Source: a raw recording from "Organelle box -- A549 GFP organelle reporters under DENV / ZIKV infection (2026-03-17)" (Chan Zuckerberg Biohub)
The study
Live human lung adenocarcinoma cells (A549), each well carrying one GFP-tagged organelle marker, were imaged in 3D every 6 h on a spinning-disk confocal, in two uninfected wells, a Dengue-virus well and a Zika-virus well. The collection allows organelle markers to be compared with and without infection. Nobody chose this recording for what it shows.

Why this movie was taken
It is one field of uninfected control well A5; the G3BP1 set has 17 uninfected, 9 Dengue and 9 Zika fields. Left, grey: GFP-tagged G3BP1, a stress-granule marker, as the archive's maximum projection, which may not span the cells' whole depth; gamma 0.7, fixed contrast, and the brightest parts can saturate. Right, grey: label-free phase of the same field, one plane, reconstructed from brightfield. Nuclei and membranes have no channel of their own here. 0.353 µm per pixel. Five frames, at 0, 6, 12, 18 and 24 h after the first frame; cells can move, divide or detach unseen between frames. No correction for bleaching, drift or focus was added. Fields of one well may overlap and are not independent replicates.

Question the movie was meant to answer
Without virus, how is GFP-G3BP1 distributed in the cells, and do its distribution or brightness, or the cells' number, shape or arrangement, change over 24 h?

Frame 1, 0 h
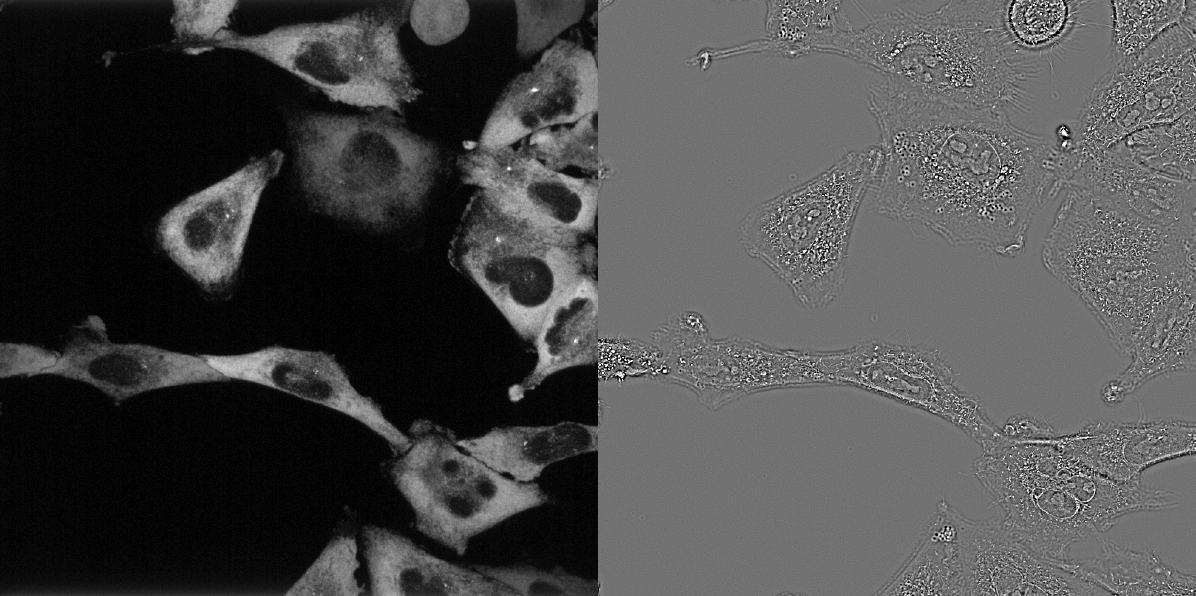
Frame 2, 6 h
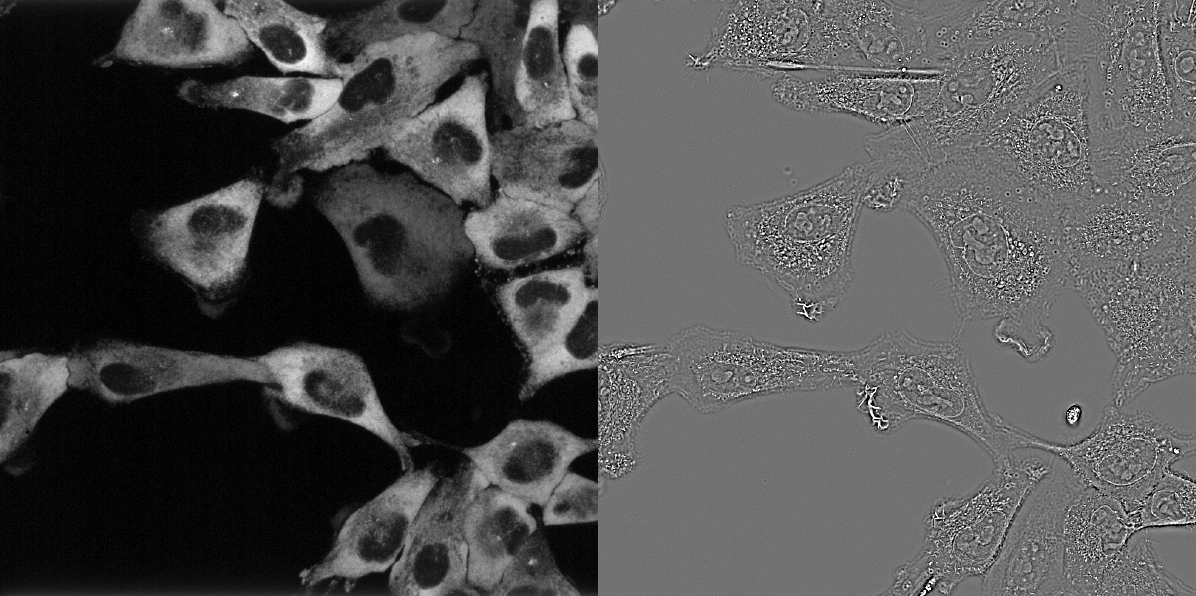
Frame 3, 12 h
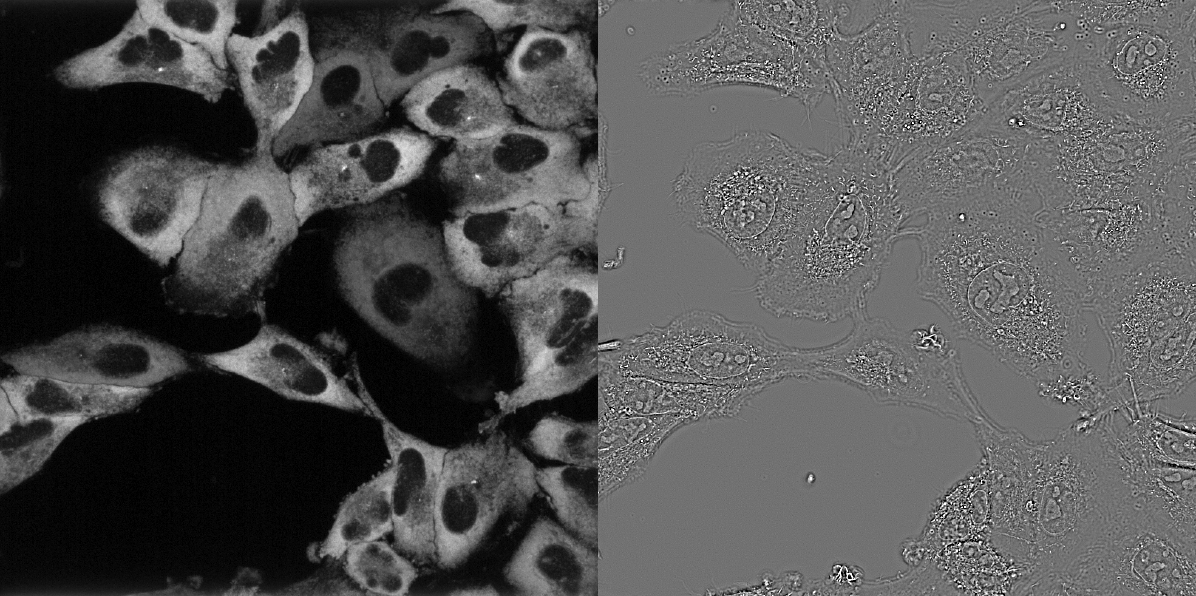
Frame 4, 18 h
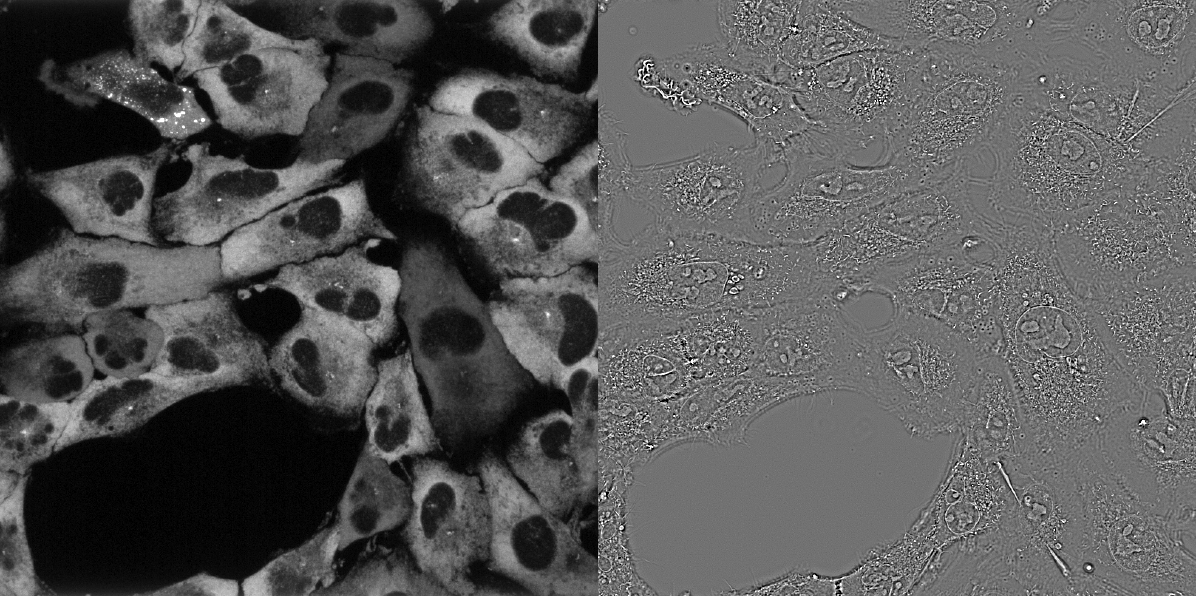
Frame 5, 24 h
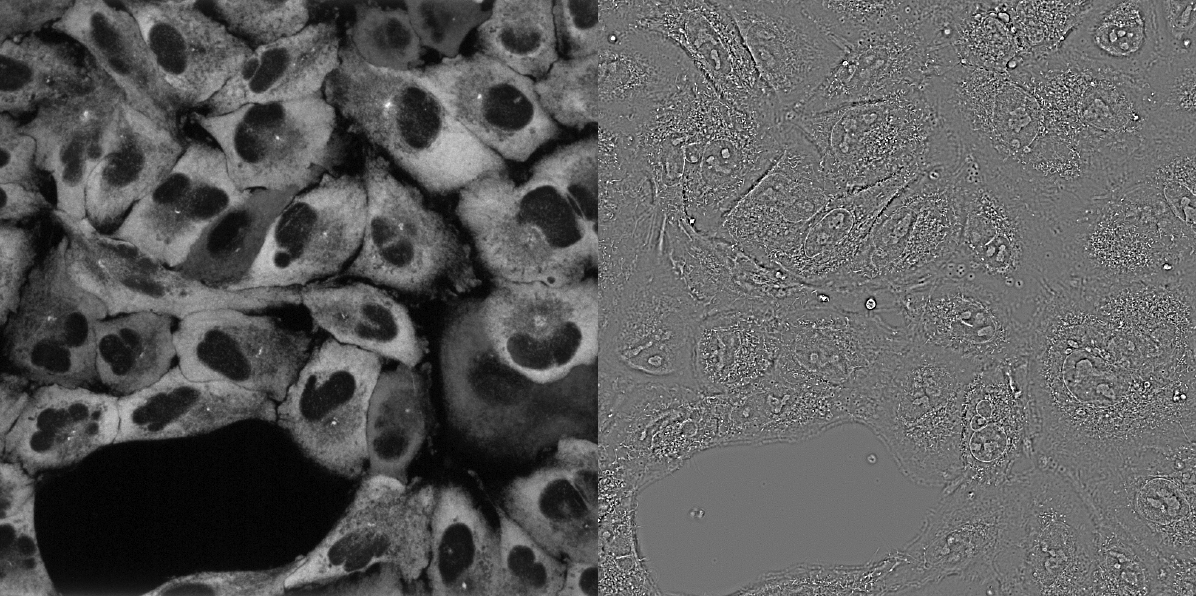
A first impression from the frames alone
A single uninfected cell fills with G3BP1 granules among smooth neighbours, then no such cell is seen 6 h later. Seen: one spread cell carries many bright granules at 18 h while cells close to it stay diffuse. No comparable cell is in the field at 24 h, and smooth cells occupy the corner. Established: G3BP1 condenses with exposed mRNA when translation initiation stalls, and well-wide stress would be expected to affect neighbours too. Inference: the trigger is private to this cell, such as proteotoxic stress, damage, early death, RNase L-type activation by self RNA, or tag aggregation. Dissolution and cell loss remain equally open, so this spontaneous event matters for the false-positive rate of infected wells.

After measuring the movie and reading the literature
One uninfected cell with bright G3BP1 granules
In untreated cultures, one lung cancer cell among roughly a hundred viewed at 18 h had gathered its G3BP1 protein into moving bright granules while its neighbours had not, and six hours later no such cell could be found around it.

What the granules are made of, what caused them and what became of the cell could not be tested: there is no RNA, translation or death marker, and frames are 6 h apart. The finding is one cell.

G3BP1 normally spreads through the cytoplasm and gathers into stress granules when translation initiation stalls. At 18 h, one spread uninfected cell at the edge of a gap carries dozens of bright G3BP1 foci. Its neighbours show only the small perinuclear dots common in this line. It is 1 of about 112 cells at that time, or 1 in about 421 cell-frames, in three uninfected movies, by automatic nucleus count.

Another movie, uninfected1_8, overlaps this field and caught the same cell a second time. Both exposures give 44 foci. Neighbours align within a pixel per axis, while parts of the granular cell shift by one to three pixels in different directions and the ruffle at its tip changes. Matching every focus failed, so movement rests on patches and on recognisable large foci. Projection may have merged foci, but does not readily explain their restriction to one cell.

Across three thresholds the cell stands out: 35, 26 and 19 clustered foci, against at most 5, 4 and 3 elsewhere in the uninfected frames tested. The Dengue and Zika movies give many such clusters, so the detector works. A single granular cell is therefore not by itself evidence of infection.

The first reader's observation holds. A trigger private to the cell is a fair inference, but its nature is open. The large foci fit ordinary stress granules better than the small RNase L-dependent bodies known in A549 (PMC7008361). The cell's right cytoplasm is slightly brighter than the neighbours sampled, but brighter regions elsewhere lack granule clusters, so expression level alone does not explain it.

Fate is undecided. Leaving the view is unlikely, since the overlapping field covers the surroundings. A changing ruffle, GFP still kept out of the nucleus and no obvious corpse favour life. A dim left side, gaps from neighbours and lower GFP than the 12 h predecessor favour injury. The predecessor's identity is itself inferred. Toxin-induced granules in the same kind of reporter mostly clear within 4 h (PMC12978184), so dissolution is possible.

The record reports no results. The nearest paper describes sporadic spontaneous granules in uninfected PACT-deficient U2OS and A549 cells (PMC11971382). What remains new is one live example. Its use is practical: a background event, and a warning that overlapping fields can count a cell twice.

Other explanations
1. Injured or early dying cell with stress granules (about 25%). For: gaps, dim left part, lower box GFP, no such cell later. Against: changing ruffle, nuclear exclusion kept, no obvious corpse. Not tested: death dye.
2. Tag aggregates (about 8%). For: no second marker; the cell's right cytoplasm (97-108) is somewhat brighter than the neighbour spots sampled (84-91). Against: 26% of foreground in this frame exceeds 92 and 13% exceeds 108 without granule clusters elsewhere; a giant cell in uninfected2_8 reaches 119-178 without such clusters, though it has faint speckles at 6 h. Level alone therefore does not explain it.
3. RNase L-dependent bodies (about 7%). For: many small foci on the left; known in A549. Against: described as small and punctate (PMC7008361), while several foci here are large.
4. Virus carry-over (about 3%). For: looks like infected-well cells. Against: no further granular cell by 24 h in four movies.
5. Imaging artefact (about 2%). Maximum projection can stack foci from different depths, merge them and inflate their number, size and contrast; it does not readily explain foci in one cell only, in two exposures. Gamma and saturation affect brightness, not presence. No averaging or excerpting is involved.

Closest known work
NEAREST: PMC11971382 (opened). A small percentage of uninfected U2OS and A549 cells lacking PACT show spontaneous stress granules and translation arrest, dependent on PKR. Same: sporadic granular cells without virus, including A549. Differs: knockout, fixed-cell staining. Left as new: only one live example in a reporter line with no reported knockout, bracketed by smooth frames.
PMC12978184 (opened): A549 G3BP1-GFP knock-in; toxin granules peak at 40 min and SG-positive cells fall to 10.3% by 4 h after washout, so a cycle can fit within a 6 h gap. Differs: toxin.
PMC6399301 (opened): spontaneous granules in mouse liver; slightly more basal granules after Bmal1 silencing in a GFP-G3BP1 line. Differs: tissue or population counts in the passages read.
PMC7008361 (opened): small punctate RNase L-dependent bodies in A549 after poly(I:C).
PMC8976915 (opened): granules induced by virus-free supernatant of infected cultures.
PMC11185092 (opened, no matching passage): G3BP1-GFP colon reporter.
PMC5404912 (abstract only): ADAR1 deletion is lethal in A549 through RNase L.

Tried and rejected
Absolute-threshold spot clustering: many false clusters at edges and in bright cells. One-to-one matching of all foci between exposures by a rigid shift: failed, 8 of 44. Phase registration between fields: correlation only about 0.2, so GFP was used. The 24 h bright perinuclear patch (about 19 µm²) as proof of recovery: rejected, because perinuclear dots are common. Faint speckles in a giant cell of uninfected2_8 at 6 h: seen, at most 3 clustered spots at 1.5x, not counted. uninfected1_8 as a replicate: rejected, same cell. Box GFP before and after: reported but crude. One longer script returned nothing and was split into checks.

